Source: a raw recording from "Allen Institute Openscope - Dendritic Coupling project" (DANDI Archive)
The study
Awake, head-fixed mice, free to run on a wheel, watch Gabor sequences and natural movies, first habitual, later with violated patterns. Two depths of visual cortex are imaged together to ask whether coupling between apical dendrites and somata depends on how well input matches prediction.

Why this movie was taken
It is one recording of many, not chosen for what it shows, from a session without reversed movies. Male mouse 656228 (Cux2-CreERT2;Camk2a-tTA;Ai93, 97 days), primary visual cortex. GCaMP6f in layer 2/3 pyramidal neurons brightens as calcium rises. Left: nominal 40 µm, aimed at apical dendrites (may include upper somata). Right: nominal 150 µm, aimed at cell bodies. Bright cells may ghost at the same spot in the other panel. Forward movies: 'flower' 0.7-9.8 s, 'Touch of Evil' 10.8-19.8, 'flower' 20.8-29.8, 'Touch of Evil' 30.8-39.8, 'worms' 40.8-49.8; blank screen for 1 s between. Running (2.5 s means) is 0-9 cm/s, highest at 12.5-20, 35-37.5 and 45-50 s. 160 frames, about 0.31 s each (3 raw frames averaged), 50.12 s; motion-corrected and denoised by the authors, shrunk, fixed contrast set separately per panel, gamma 0.7. Scale not recorded.

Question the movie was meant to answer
Does fluorescence change in either plane, where and when, and does any change relate to movie, blank screen, running or the other plane?

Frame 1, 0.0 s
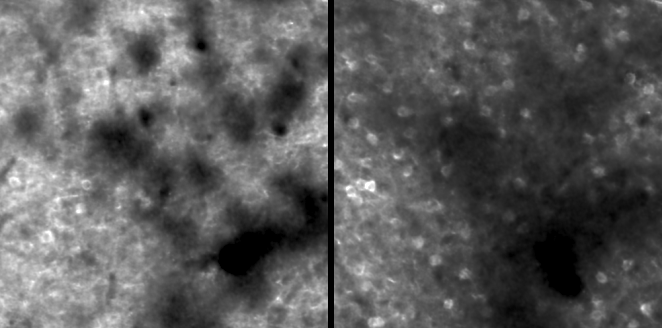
These are layer 2/3 pyramidal neurons of mouse primary visual cortex, imaged at two depths. Each cell sends an apical dendrite toward the pial surface. In general, local and feedforward visual input arrives largely on basal and proximal dendrites, while the apical tuft also receives feedback from other areas; spikes and dendritic depolarisation let calcium in, which GCaMP6f reports with a decay of several hundred milliseconds. The study asks whether apical and somatic activity couple differently when input matches or violates expectation. This stretch can show only how activity follows forward movies, blanks and running.

In the deeper plane, scattered somata appear as rings because the indicator fills cytoplasm but is largely excluded from the nucleus, the usual look of healthy expressing cells. The shallow plane is mostly a dense felt of dendrites and axons, with a few ring-like bodies that could be upper somata or ghosts from below. Blood vessels probably cast the dark patches, since blood absorbs light and contains no indicator.

The first movie has not yet started. Most somata are dim, while a small cluster near the deep plane's left edge is much brighter. These cells may be spiking or simply express more indicator; one frame cannot tell.

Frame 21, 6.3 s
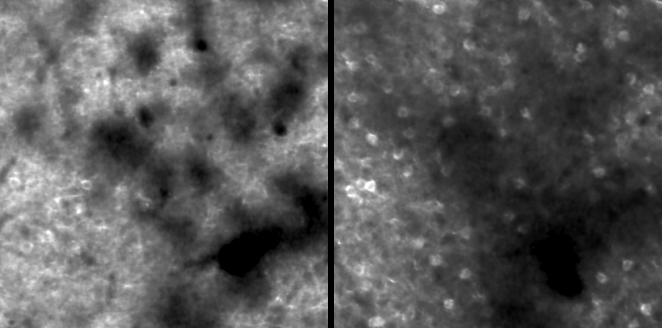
A few deep-plane neurons fire strongly while the rest of the population stays near baseline, the sparse activity typical of layer 2/3. Three deep somata, far apart, brighten together at 1.3 s, about 0.6 s after "flower" begins. Two, one left of centre and one in the upper middle, have largely faded by 1.9–2.2 s. The third, near the upper right edge, is saturated by 1.6–2.5 s, still bright at 3.2 s and nearly back to its resting ring by 4.1 s, probably a longer spike burst followed by calcium clearance and indicator unbinding. A soma in the left-edge cluster flares at 3.2 s and has subsided by 4.1 s, and a soma just above the cluster peaks at 6.0 s. The cluster's brightest member barely changes throughout, which favours high expression or steady elevated calcium over a brief burst.

The early trio could be a response to movie onset, and the later flares to particular movie features, or all could be spontaneous; a repeat is needed to tell. The shallow neuropil shows no clear overall change at movie onset. Its faint spot at 1.6–2.8 s follows the upper-right soma's position and time course, so it is probably a ghost and not dendritic calcium.

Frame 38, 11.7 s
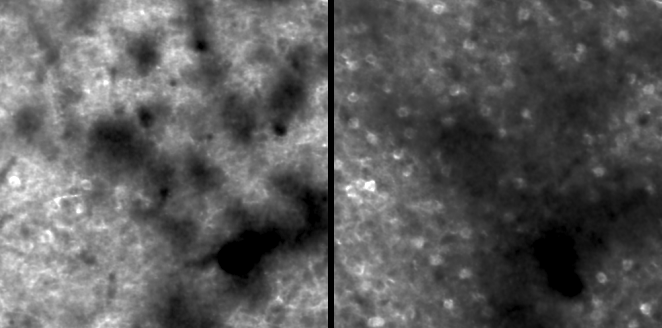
A neuron with its cell body in the shallow plane becomes active shortly after "Touch of Evil" begins. This soma, near the left edge, keeps its dim ring through the rest of "flower" and the blank at 10.7 s, then is bright and filled at 11.7 s, about 0.9 s into the new movie. The ring probably fills because strong cytoplasmic signal above and below blurs over the nucleus. No comparable flare appears at exactly that spot in the deep plane, so it is probably an upper layer 2/3 soma. It therefore says little about apical dendrites. The response could follow movie onset, but one event cannot separate that from spontaneous firing or rising arousal before the 12.5 s running bout. The surrounding shallow neuropil also brightens slightly and diffusely by 11.7 s, after sitting a little low through the blank, which leaves room for a shared change in state.

In the deep plane, the soma just above the bright cluster dims after 6.3 s, consistent with a decaying transient. During the rest of "flower" two other deep somata, one in the lower left and one in the upper middle, flicker at 6.9 and 7.3 s and are quiet within a second, so single cells keep taking turns.

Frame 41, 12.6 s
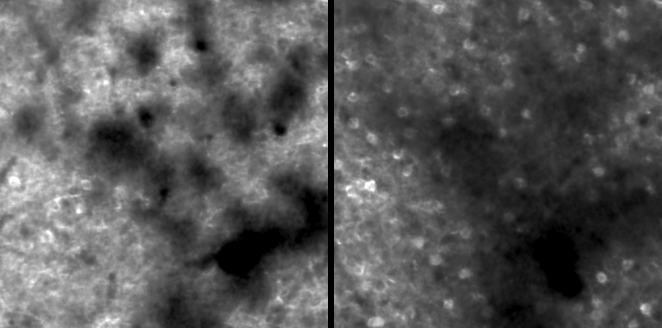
A thin, branched process in the shallow plane, probably a stretch of dendrite from a layer 2/3 pyramidal cell, fills with calcium and clears it. It lies to the right of the flared soma, brightens from 11.7 s to a peak at 12.0 s, and is back to a faint line by 12.6 s while keeping its shape. That pace fits a brief GCaMP6f transient. No matching bright structure sits at this spot in the deep plane, which argues against a ghost. Its parent soma is not identified, so a back-propagating spike, a local dendritic event or even an axon remains possible. A second shallow stretch, at the bottom edge, brightens at 12.3 s and weakens at 12.6 s.

The flared soma peaks at 12.0 s and is already clearing by 12.6 s, more slowly than the process. Thin processes generally clear calcium faster than somata because they have more membrane per volume.

These events ride on a small shared change: diffuse neuropil in both planes is several per cent brighter at 11.7–12.3 s than during the blank, then falls back by 12.6 s. Because it rises and falls before the 12.5 s running bin, it could reflect arousal ahead of movement or early "Touch of Evil" content, though slight axial brain movement can also change diffuse brightness.

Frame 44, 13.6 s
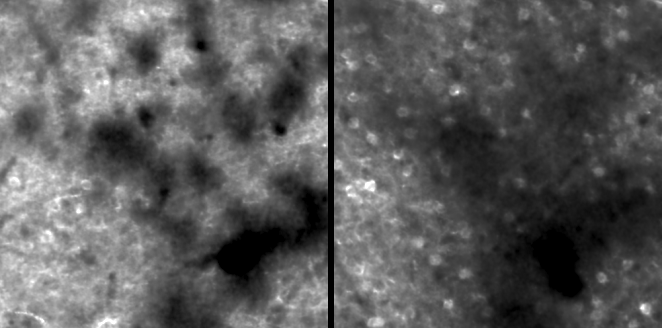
Several separate sites become active as running reaches one of its highest bins, still during "Touch of Evil". In the deep plane, a layer 2/3 soma in the upper middle goes from a dim ring at 12.6 s to bright and filled at 13.2 s, then is already fading at 13.6 s. That fits a short spike burst.

In the shallow plane, a thin, beaded process in the lower left corner emerges at 12.9 s and is bright at 13.2–13.6 s. The stretch at the bottom edge just to its right, which had weakened at 12.6 s, brightens again to a peak at 13.2 s. No deep structure has this shape, so a ghost is unlikely. The beads could be spines on a dendrite or axonal varicosities. A small deep spot at the rim of a soma not far from the process brightens and fades in the same frames, 12.9–13.6 s. That timing would suit a soma and its own dendrite, but the two are offset laterally and nothing joins them, and the upper-middle soma fires at the same moment far away, so coincidence is easy here.

The shallow soma that flared earlier falls back to a dim ring, ending its transient. Diffuse neuropil in both planes begins to brighten again by a few per cent from 13.2 s, a hint of a shared rise as the mouse runs.

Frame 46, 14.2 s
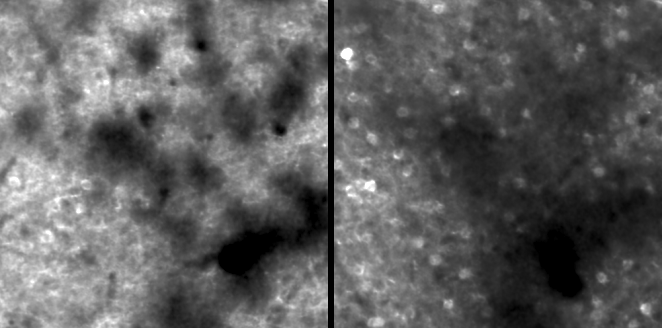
A new layer 2/3 neuron fires hard in the deep plane, near its upper left edge. Its soma is still a dim ring at 13.9 s and is filled and saturated by 14.2 s. A rise within one frame (about 0.3 s) fits a burst of spikes, though saturation hides its true size. The soma touching it below barely changes, so this burst stays cell-specific even between neighbours. The shallow plane shows a fainter spot at nearly the same place, appearing in the same frame; such a match is probably a ghost, so no apical counterpart can be claimed.

Meanwhile, the shallow processes at the lower left corner and bottom edge lose their calcium signal, weaker at 13.9 s and nearly lost in the neuropil by 14.2 s. The upper-middle deep soma has dimmed.

Behind these single-site events, diffuse signal rises across both planes at 14.2 s, to roughly a tenth above the quiet level of the earlier "flower". It grows most where neuropil is brightest and leaves vessel shadows dark, so stray light from the screen is unlikely. A running-related rise in many axons and dendrites is plausible: locomotion raises excitatory responses in V1 during visual stimulation [PMC5030095]. Axial movement during running could contribute.

The neuron's burst comes about 3.4 s into "Touch of Evil"; the repeat near 34.2 s will test whether the movie drives it.

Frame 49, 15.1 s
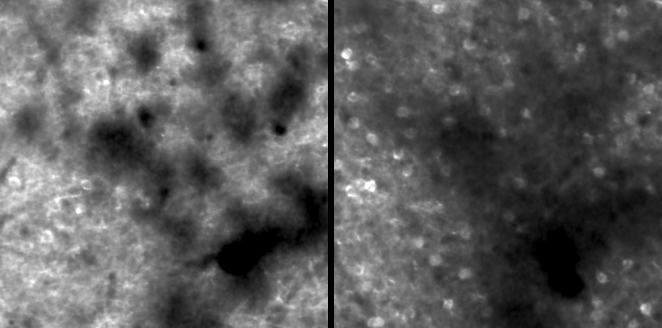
The deep-plane neuron near the upper left edge is ending its burst and starting to clear calcium. Its soma stays saturated through 14.8 s and has fallen to a moderately bright cell by 15.1 s. This probably reflects firing over a few hundred milliseconds, followed by calcium extrusion and indicator unbinding. The probable ghost in the shallow plane is strongest at 14.5 s, weaker at 14.8 s and nearly gone by 15.1 s. Being unsaturated, it suggests the soma peaked near 14.5 s.

In the shallow plane, a pinpoint structure beside the large dark central-left patch brightens at 14.5–14.8 s and is fading by 15.1 s. No deep soma lies beneath it, so it may be a bouton, a spine or a dendrite seen end-on. A deep lower-left soma also brightens briefly at 14.5 s.

The diffuse rise across both planes crests at 14.2–14.8 s and falls back by 15.1 s. It spans the whole field, unlike the single-cell bursts, and comes and goes within the running bout, so it does not simply track average speed. It probably reflects many neurites being slightly more active together, with axial movement as the main alternative, since shifts of a few microns during locomotion alter fluorescence in V1 [PMC7318612].

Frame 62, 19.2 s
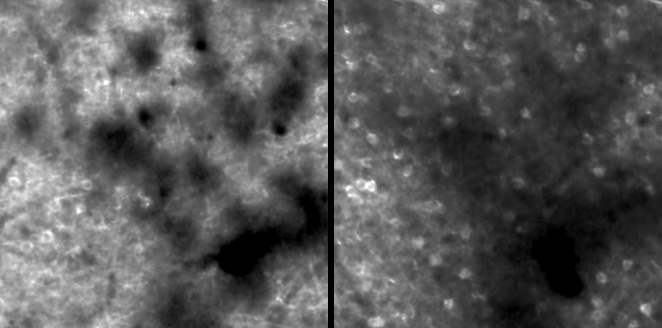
The deep-plane neuron near the upper left edge fires a second burst in the same "Touch of Evil" presentation. Its soma is nearly back to rest by 15.8 s, bright at 17.0 s, strongest at 17.3 s and almost dim by 18.0 s, so it clears its calcium between bursts, and its earlier flare was not a one-off. This burst is weaker than the first. Another deep soma, near the right edge, is saturated at 17.3–17.7 s, about 6.5–6.9 s into the movie, and has largely subsided by 18.6 s.

In the shallow plane, a short, curved process to the right of the earlier branched one brightens at 18.0 s, is strongest at 18.3–18.6 s and is fading at 19.2 s. No matching deep structure lies beneath it, so this is probably dendritic or axonal calcium, not a ghost; its parent cell is unknown. A deep patch just below the twice-bursting cell also brightens at 18.0 s and is weak by 18.6 s.

During this fastest stretch of running, several other deep somata flicker one at a time between 15.8 and 17.3 s, and diffuse signal stays about 5% raised in both planes from roughly 16 to 18 s before returning to baseline by 19.2 s. Activity therefore has two layers here: staggered, cell-specific firing, and a small field-wide rise that accompanies running.

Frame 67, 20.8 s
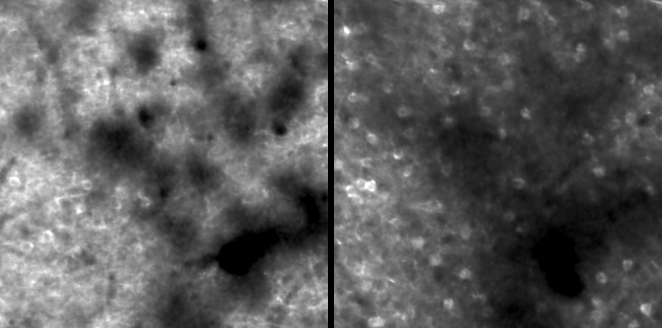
A deep-plane layer 2/3 neuron, cut by the left edge near the upper corner, fires as "Touch of Evil" ends and keeps an elevated signal through the blank. Its soma is a small bright spot at 19.2 s, flares at 19.5–19.9 s, weakens around 20.2 s and is bright again by 20.8 s, so it probably fired more than once. Because the rise precedes the blank at 19.8 s, movie offset cannot have started it; late movie content, running or spontaneous firing remain possible.

In the shallow plane, the curved process near the earlier branched one finishes clearing calcium, fading to a faint line by 20.8 s.

Most deep somata stay steady as the screen goes blank. The diffuse signal that was raised during the fastest running is back near baseline in both planes, dips slightly around 20.2 s and ticks up at 20.8 s, changes no larger than its ordinary fluctuation, so the blank brings no clear shared response. "Flower" is only just restarting, so its repeat cannot be judged yet.

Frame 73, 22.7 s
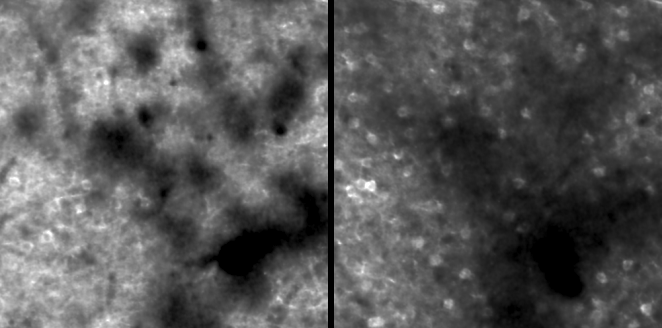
The deep layer 2/3 population stays quiet as "flower" restarts, and none of the three neurons that fired soon after the earlier onset repeats its response. The strongest, near the upper right edge, was saturated about 1–2 s into the first "flower"; at the matching time, around 22.3 s, no soma there flares, and its two companions also stay at rest through 22.7 s. This weakens the idea that movie onset or an early movie feature reliably drives them, although single-trial responses in visual cortex vary and running state may differ. The left-edge cluster cell's matching moment, near 23.3 s, is still to come.

The edge-cut deep soma near the upper left corner clears calcium as the movie begins, half-faded by 21.1 s and at rest by 21.8 s. A decay of about a second after its last peak is the ordinary tail of a GCaMP6f transient after firing stops.

In the shallow plane, the processes near the earlier branched dendrite stay faint. Neither plane shows a clear shared rise at movie onset.

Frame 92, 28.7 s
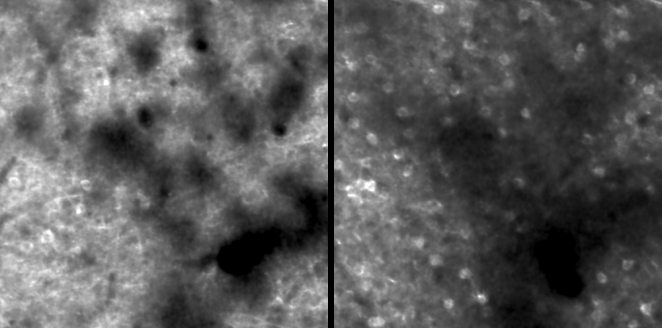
The twice-bursting neuron near the deep plane's upper left edge fires again, this time during "flower". Its dim soma at 23.6 s is saturated from 24.3 s and back to a faint ring by 25.8 s, while the soma below stays steady. The burst starts about 3.5 s after movie onset, the same delay as its first "Touch of Evil" burst, although it was silent at that point in the first "flower". So it is not selective for one movie and does not need the fastest running. Elapsed time since onset, features shared by both movies or spontaneous bursting could explain it.

In the shallow plane, a pinpoint beside the dark central-left patch is faintly bright at 24.6–24.9 s. The same spot accompanied the 14.5 s burst but not the 17.0–17.3 s one, so any link to this cell is loose.

The left-edge cluster shows no flare around its matching moment, weakening a reliable "flower" response. Late in the movie, the right-edge soma that fired at 17.3–17.7 s fires again, more weakly, at 27.4–27.7 s. It too keeps its delay, about 6.6–6.9 s after onset, in a different movie, and it too was silent then in the first "flower". A lower-middle soma lights up at 28.4–28.7 s. Activity remains sparse and staggered.

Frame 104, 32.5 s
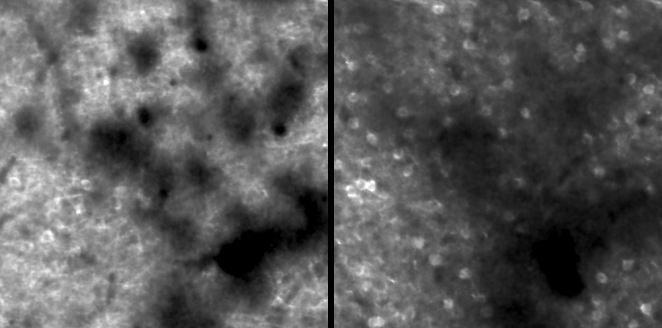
The edge-cut deep neuron near the upper left corner fires around the blank, while most of the population stays quiet. It is the same cell that was active from 19.2 s through the previous blank. Its soma is inconspicuous at 29.3 s, bright by 29.6 s, weaker at 30.3 s, bright again at 30.6 s, and fading at 31.2 s after "Touch of Evil" begins. Two peaks again suggest two bouts of firing. The first precedes the blank at 29.8 s, as it did before, so loss of visual input did not start either episode. Both began late in a movie, about 8.4 and 8.8 s after onset, so late timing within the trial or spontaneous firing fits better than an offset response. The next movie end, at 39.8 s, offers another test.

The lower-middle soma is already dimmer at 29.3 s, ending its brief transient.

In the shallow plane, the left-edge soma that flared 0.9 s into the first "Touch of Evil" remains a ring at 31.8 s, close to its matching moment, and the branched process beside it stays steady. This weakens a reliable movie-onset response. Neither plane shows a clear shared rise.

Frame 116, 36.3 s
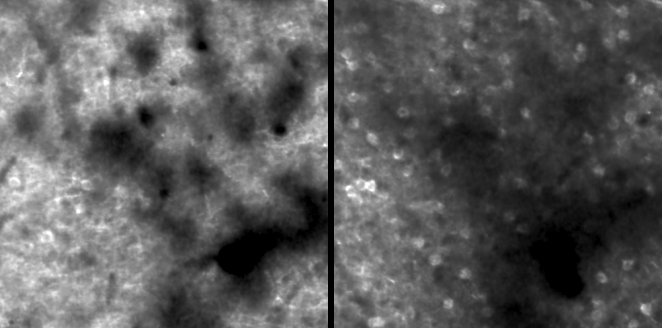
The neuron near the deep plane's upper left edge repeats its burst at almost the same point in "Touch of Evil". Its soma is a dim ring at 33.7 s, saturated at 34.4 s, partly cleared at 35.0 s and near rest by 35.6 s, closely following its onset 20 s earlier. The soma below stays steady. This burst precedes the fast-running bin at 35 s, so fast running seems unnecessary. The burst is reliable across the two showings, but its "flower" burst had the same delay, about 3.5 s after onset, so locking to elapsed time fits as well as locking to film content; chance is also possible. Its second burst's match, near 37 s, is the next test.

The shallow pinpoint beside the dark central-left patch brightens too, but it peaks at 34.7–35.0 s and stays bright at 35.3 s, when the soma is nearly at rest. That lag argues against a simple ghost, and a bouton or neurite sharing the input fits at least as well as this cell's own dendrite.

Separately, a shallow left-half soma flares briefly at 33.7 s, with no deep match. A thin upper-left process brightens from 35.9 s, after the deep soma's recovery, so it is not a simple counterpart of that burst. Diffuse shallow neuropil begins to brighten by 36.3 s, within the running bout.

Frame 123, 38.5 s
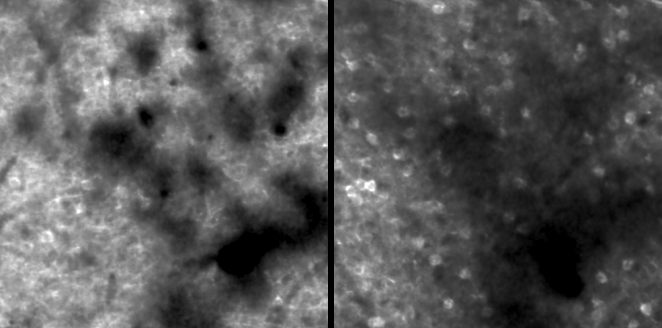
The right-edge layer 2/3 neuron in the deep plane fires a strong burst late in "Touch of Evil". Its soma brightens by 37.2 s, is saturated at 37.5–37.8 s, partly cleared at 38.1 s and close to its resting ring by 38.5 s. This is the same cell that fired at 17.3–17.7 s and, more weakly, at 27.4–27.7 s. All three bursts begin about 6.4–6.6 s after movie onset, two in "Touch of Evil" and one in "flower". Both "Touch of Evil" bursts saturate, so movie content may set the strength, but the shared delay leaves elapsed time or chance possible. A faint shallow spot above it follows its time course, probably a ghost.

The neuron near the upper left edge does not repeat its second burst: its soma stays dim through 36.9–37.5 s, its matching moment. Only its first burst recurred, so at most part of its firing is time-locked.

In the shallow plane, the thin upper-left process loses its calcium signal, while a pinpoint just above the large dark patch is bright at 37.2–37.8 s, perhaps a spine or bouton.

Diffuse signal rises across the field in both planes from about 36.6 to 37.8 s, shallow neuropil by roughly 8% from its level at 35 s, and falls by 38.5 s. Like the rise at 14.2–14.8 s, it comes with fast running and not with the same movie moment, favouring behavioural state or running-related axial movement over film content.

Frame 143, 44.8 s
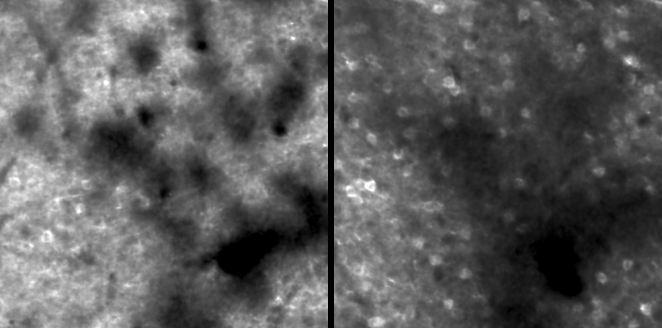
A different set of layer 2/3 neurons takes turns firing as the screen goes blank and "worms" begins. In the deep plane, a soma near the upper right edge goes from a dim ring at 38.5 s to bright at 39.4 s and peaks three times, at 39.7, 40.7 and 41.9 s, before returning near rest by 43.2 s. The partial falls between peaks suggest repeated bouts of firing spanning movie, blank and new movie. The rise precedes the blank, so movie offset did not start it, and the cell was silent at the first "Touch of Evil" ending.

A left-half soma is saturated at 42.2–42.6 s and dim by 43.8 s, a brief burst within "worms". At 44.4–44.8 s an elongated cell near the upper right edge brightens, and so does an upper-middle soma that touches the one active at 13.2 s, just before the 45 s running bin. Shallow pinpoints near the elongated cell rise in the same frames but are offset, so a simple ghost is unlikely; they could be its slanting dendrite, but nothing connects them.

The shallow pinpoint beside the central-left patch brightens at 41.9 s while the upper-left neuron stays at rest, so it can be active without that cell's bursts. The edge-cut cell shows no flare from 39.4 to 41.6 s, so it does not respond at every movie end. Neither plane shows a clear shared rise, and "worms" has no repeat for testing movie-locking.

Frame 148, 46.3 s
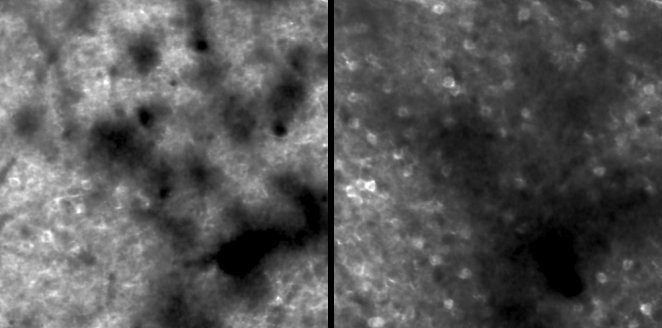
The upper-middle deep neuron fires twice in quick succession during "worms". Its soma is bright at 44.8 s, falls to a dim ring by 45.4 s, then refills more brightly at 45.7–46.0 s and is already clearing by 46.3 s. The dip between peaks shows that two separate bouts of firing, not one long burst, probably drove it. The second falls in the fast-running bin, but the first precedes it, and the soma touching it below, which fired at 13.2 s, stays near rest, so a general arousal response is unlikely.

The elongated deep cell near the upper right edge loses most of its signal by 45.1 s and is near rest by 45.4 s. The offset shallow pinpoints beside its position fade at the same time, having risen with it, which modestly strengthens the idea that they are its slanting dendrite. Shared input to two different cells would look the same, and one joint transient cannot decide.

The shallow processes in the left half, including the branched one, stay at or slightly below their usual level. Neither plane shows a shared rise as running speeds up, unlike the bouts near 14 and 37 s.

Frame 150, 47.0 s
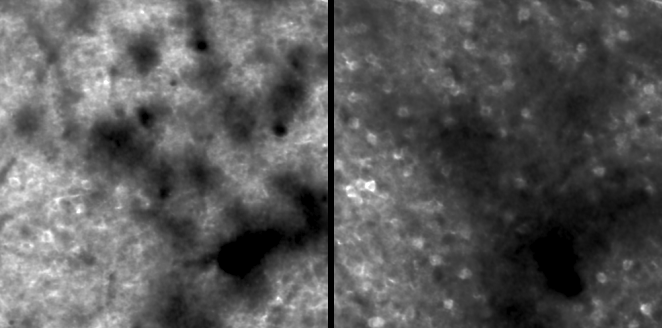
The upper-middle deep neuron finishes clearing calcium from its second bout of firing, and no new cell body takes its place. Its soma, still the brightest in its neighbourhood at 46.3 s, is weaker at 46.7 s and a dim ring by 47.0 s, so the nucleus stands out again as cytoplasmic signal falls. A return to near rest about 1 s after the peak fits a short burst followed by extrusion and indicator unbinding. The soma touching it below stays near its resting level throughout, again pointing to cell-specific firing.

In the shallow plane, no process shows a matching decay above the deep soma. A small spot at the bottom edge, far from it, brightens at 46.7–47.0 s, perhaps a brief event in a single neurite.

Both populations otherwise stay steady during "worms", and diffuse neuropil is slightly below its usual level although running is in one of its faster bins. Faster running is therefore not always accompanied by a shared rise.

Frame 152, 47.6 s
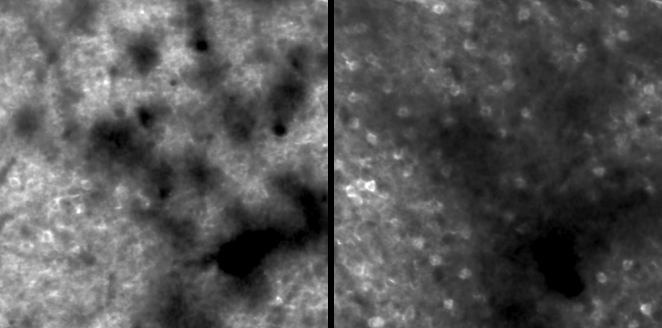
Neither plane shows a clear new calcium event: the layer 2/3 population stays near baseline during "worms", although running is still in one of its faster bins. In the deep plane, the upper-middle neuron remains a dim ring through 47.6 s, so its second bout has ended without a third. The brightest cell of the left-edge cluster keeps its steady brightness, still favouring high expression or sustained calcium over bursts.

In the shallow plane, the small bottom-edge spot has faded by 47.3 s. The branched process, the compact bright spot beside it and the nearby ring-like bodies hold their shape and nearly their brightness. Such a steady signal, over a time in which a GCaMP6f transient would normally decay appreciably, probably reflects baseline indicator, not fresh dendritic activity. Diffuse neuropil is a few per cent low in both planes, so this stretch of running, unlike the bouts near 14 and 37 s, comes with no shared rise; speed alone does not set it.

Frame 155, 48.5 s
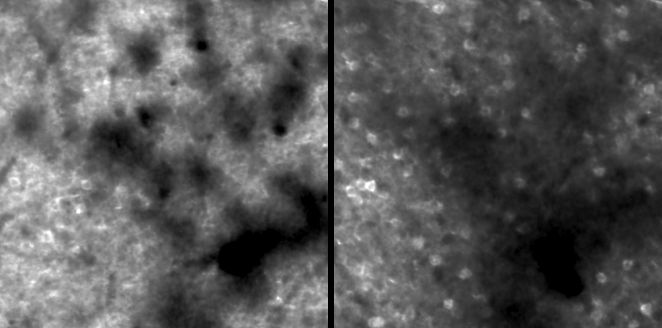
The layer 2/3 population stays quiet late in "worms", and the silence is informative at one place. The right-edge deep neuron fired about 6.5–7 s into both "Touch of Evil" presentations and the second "flower", but it does not fire at the matching time here, around 47.3–47.9 s, or by 48.5 s. It was also silent then in the first "flower", so it kept its delay in three consecutive presentations out of five. This modestly weakens the idea that elapsed time since movie onset alone drives it and leaves movie content, changing state or chance as explanations. One trial cannot decide, because responses vary.

The upper-middle deep neuron stays at its resting ring, with no third bout. In the shallow plane, the branched process, the compact spot beside it and the ring-like bodies keep their brightness. With running still in its faster bins, neither plane shows a shared rise.

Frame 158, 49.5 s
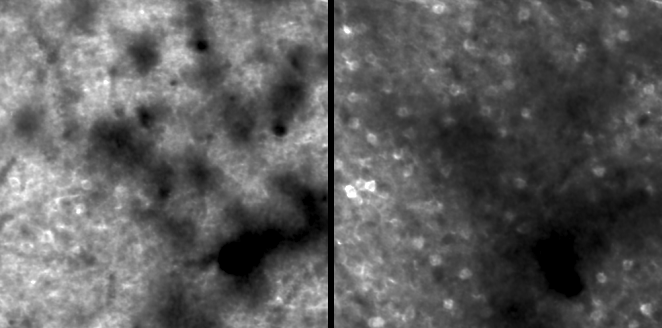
One member of the deep plane's left-edge cluster fires as "worms" nears its end, breaking the quiet stretch. Its soma is a ring at 48.5 s, bright at 48.9 s, filled and saturated at 49.2 s and already clearing by 49.5 s, which fits a short spike burst. The brightest neighbour stays steady, so the cluster's constant glow describes that neighbour and not every member. This is the cell that flared at 3.2 s, about 2.5 s into "flower", so its firing is tied neither to one movie nor to a fixed time after onset.

The edge-cut deep soma near the upper left corner begins to brighten at 49.2 s and is strong at 49.5 s. This is the cell that was active around two earlier blanks; again the rise precedes the blank, due at 49.8 s, so movie offset cannot have triggered it. Its three episodes began about 8.4–8.8 s after onset, in three different movies.

The shallow plane shows no clear counterpart to either cell; a lower-left spot brightens only briefly at 48.9 s. Diffuse signal now rises a few per cent in both planes from 49.2 s, during running, so these cell-specific events again sit on a small shared change.

